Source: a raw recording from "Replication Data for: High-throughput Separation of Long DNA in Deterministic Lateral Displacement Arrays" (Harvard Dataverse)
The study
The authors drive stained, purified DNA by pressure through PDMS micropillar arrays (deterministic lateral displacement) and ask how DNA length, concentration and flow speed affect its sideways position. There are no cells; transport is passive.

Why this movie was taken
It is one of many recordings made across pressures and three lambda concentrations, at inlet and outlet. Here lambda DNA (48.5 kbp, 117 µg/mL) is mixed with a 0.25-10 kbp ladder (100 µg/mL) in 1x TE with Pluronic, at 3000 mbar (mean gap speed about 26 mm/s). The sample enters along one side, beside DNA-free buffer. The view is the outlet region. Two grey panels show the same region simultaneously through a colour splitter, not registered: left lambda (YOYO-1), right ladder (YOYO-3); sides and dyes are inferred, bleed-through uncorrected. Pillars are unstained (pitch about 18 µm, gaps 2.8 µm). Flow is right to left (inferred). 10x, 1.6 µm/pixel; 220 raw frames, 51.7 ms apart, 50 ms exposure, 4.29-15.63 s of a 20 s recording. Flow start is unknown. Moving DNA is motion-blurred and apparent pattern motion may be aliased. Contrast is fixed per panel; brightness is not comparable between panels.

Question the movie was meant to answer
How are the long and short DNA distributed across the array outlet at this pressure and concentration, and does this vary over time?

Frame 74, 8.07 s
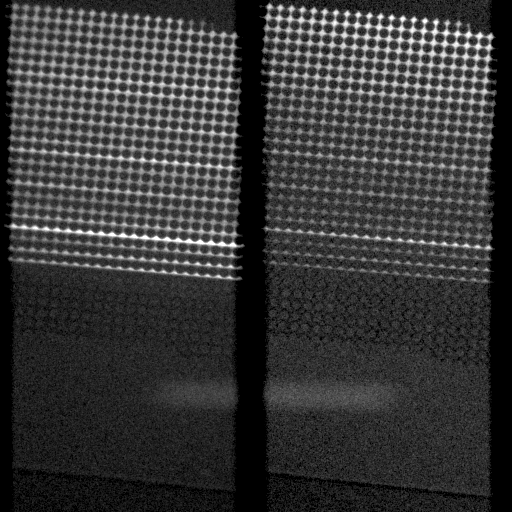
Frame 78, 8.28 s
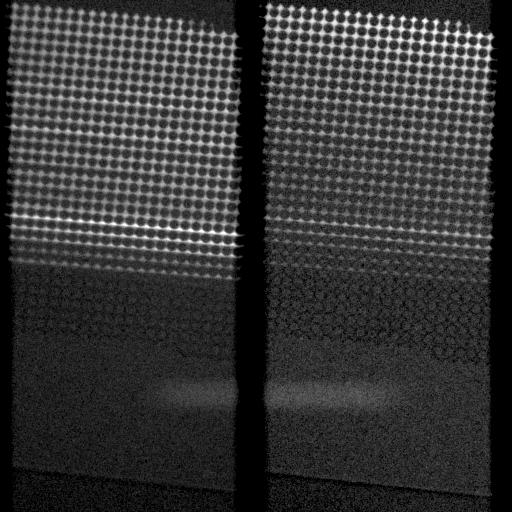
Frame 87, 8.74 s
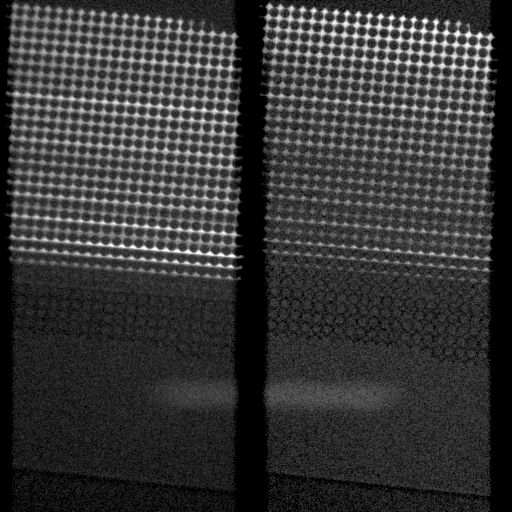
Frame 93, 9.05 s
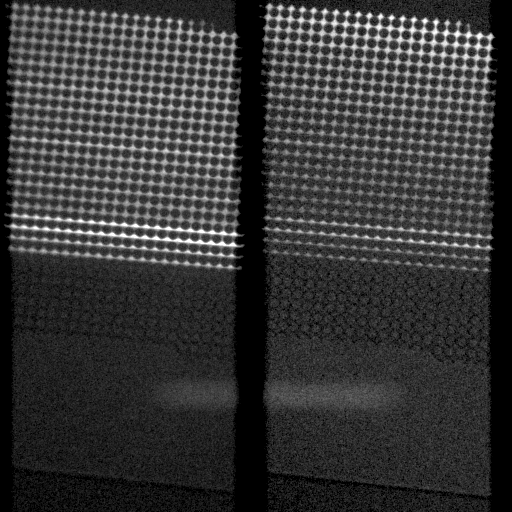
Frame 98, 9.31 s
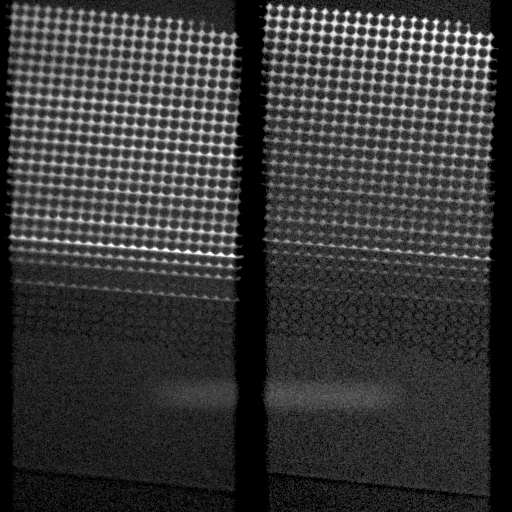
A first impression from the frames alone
A specific far row is filled intermittently, and early faint traces may belong to the same path. Frames: a lane four rows beyond the favoured row is clear at 9.31, 12.32-12.37 and 13.51 s, weaker at 12.68 and 15.63 s. The notes also record traces 'two rows past the edge' at 6.98-7.03, 8.12 and 8.69 s. If the edge then was the usual edge lane, these are the same row, a link the notes did not make. The row can fill while the rows between hold only haze (13.51 s), so it is not the tail of the main distribution. Strong fillings cluster after about 12.3 s, although the main edge does not drift. Inference: a small fraction of lambda, perhaps entangled groups or cos-end concatemers, reaches a distinct displaced path in bursts; alternatively an upstream defect routes DNA there. The apparent rise in use could be chance.

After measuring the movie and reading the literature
Dense DNA flickers along single outer pillar lanes
In one fast recording of concentrated phage DNA in a pillar array, a far outer lane lit up sharply nine times in eleven seconds, but the lane beside it and the edge lanes at two other pressures flicker too, so this looks like the unsteady edge of a crowded DNA stream and not a special route, although its cause was not tested.

The tests that would settle the cause, a replicate recording, a second device, ligated lambda and faster imaging, cannot be run here. What follows describes one recording per condition.

The first reader saw a lane four rows beyond the favoured outer row fill now and then, and suspected that faint early traces lay in the same lane. Both are correct. After straightening, the traces at 6.98, 8.12, 8.69, 9.31, 12.3, 12.7-12.9 and 13.5 s all fall in one lane. It is lit in 52 of 220 frames, with nine sharp fills of one to seven frames; the next lane out stays flat. Signal passes from right to left as in the main lanes, so this is moving DNA. The 50 ms exposure hides structure within a fill but cannot create the lane; the 11 s excerpt limits the count.

A special route is not supported. The lane just inside is also intermittent, with 37 sharp-fill frames. At 2000 mbar the flickering lane is one row further in, with 26 sharp fills and none in the far row; at 100 mbar several rows further out are used sporadically. The late rise is not significant: four of nine fills come after 12.3 s. Concatemers are unlikely, since the lambda was heated and chilled to remove them.

The best reading is the ragged outer end of a crowded, unsteady DNA stream, divided into lanes by the pillars. The source paper reports such unsteadiness for concentrated T4 DNA and ascribes it to entanglement and viscoelasticity; the same group describes waves and vortex shedding of concentrated lambda. That mechanism is untested here, and the dilute movie's edge also fluctuates mildly.

Some measurements go against a plain tail. The far lane is burstier than its neighbours, variance over mean 12.0 against 2.4-5.7, so it is not simply a thinned stream. It outshines the lane inside it in nine of nine sharp fills, and row +2 is below its median in four of nine. Against a claim that lanes fill independently, weak signals in rows +3 and +4 coincide in 36 frames against 20.6 expected; sharp fills coincide in two against 3.4, too few to prove independence. No sideways shift of the whole stream is seen.

What is left beyond the source paper is a lane-resolved description of outer-edge flicker for lambda: a modest new case of a known instability.

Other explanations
1. Row-specific routing (upstream defect, preferred path), 8%. For: all 9 fills lie in one row; row +4 is unusually bursty. Against: row +3 flickers; row +4 empty at 2000 mbar; rows further out used at 100 mbar. A defect active only at 3000 mbar, or a second device, is untested.
2. Entangled groups displaced as larger units, 12% as a separate cause. For: the authors propose 'super-molecules'; compact bright objects travel far lanes at 100 mbar at about 20 px/frame. Against: strong fills here are extended over frames; size not measurable.
3. cos-end concatemers, 3%. Against: lambda was heated at 65 C for 10 min to remove concatemers, then chilled. Re-joining during 50 C staining or storage is not excluded; ligation control cannot be run.
4. Fluctuating sample supply or pressure, not excluded (within the untested 40% on cause). Lanes do not flicker in step (adjacent-lane r -0.10 to 0.30), which speaks against a global pulse.
5. Artefact, under 2%: lane +5 flat, onsets move through the field.
6. Rising use with time: not shown (p 0.08-0.35).

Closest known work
PMC9611613 (opened; source, nearest): same device and series; instabilities in time and along the stream for concentrated T4, 'super-molecules' proposed. Left as new: lane-resolved intermittent filling of the outer edge, for lambda, in one recording.
PMC10893274 (opened by keyword passages): vortex growth and shedding, synchronised switching and device-scale waves of concentrated lambda in quadratic and hexagonal arrays; says such waves interfere with DLD sorting. Differs: no buffer sheath or single-lane statistics in the passages; cites De 2017 'Lane change in flows through pillared microchannels', not found in the search.
PMC10603618 (opened by keyword passages): DNA waves and dead-zone washing in triangular-pillar arrays. Differs: device-wide waves.
PMC5827740 (not opened, abstract only): viscoelastic fluid changes the critical size; no temporal intermittency in the abstract.

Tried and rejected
- Lane independence: rejected as a general claim. Weak signals of rows +3 and +4 co-occur (36 frames against 20.6); only sharp fills look unrelated, and 2 against 3.4 has little power.
- Simple thinning of a steady packet stream: variance/mean 12.0 in row +4 against 4.5 in row +3 does not fit well.
- Late rise: not significant.
- Sideways shift of the stream (anticorrelation with inner rows): not seen.
- Fixed special row: registration to 2000 and 100 mbar (ncc 0.82-0.97) does not support it; dilute and 10 mbar could not be registered (ncc at most 0.46).
- Ladder-specific signal: none apparent.
- Dilute control: outer lanes fluctuate mildly (excess CV 0.24-0.33, skew to 2.1), so flicker is not strictly confined to concentrated lambda; a bright spot and ladder bleed make it weak.
- 100 mbar speed by correlation may lock to the pillar pitch; visual slopes give about 20 px/frame.
- Not runnable: second device, replicate at 3000 mbar, ligated or re-heated lambda, shorter exposure, remaining 9 s of the recording.

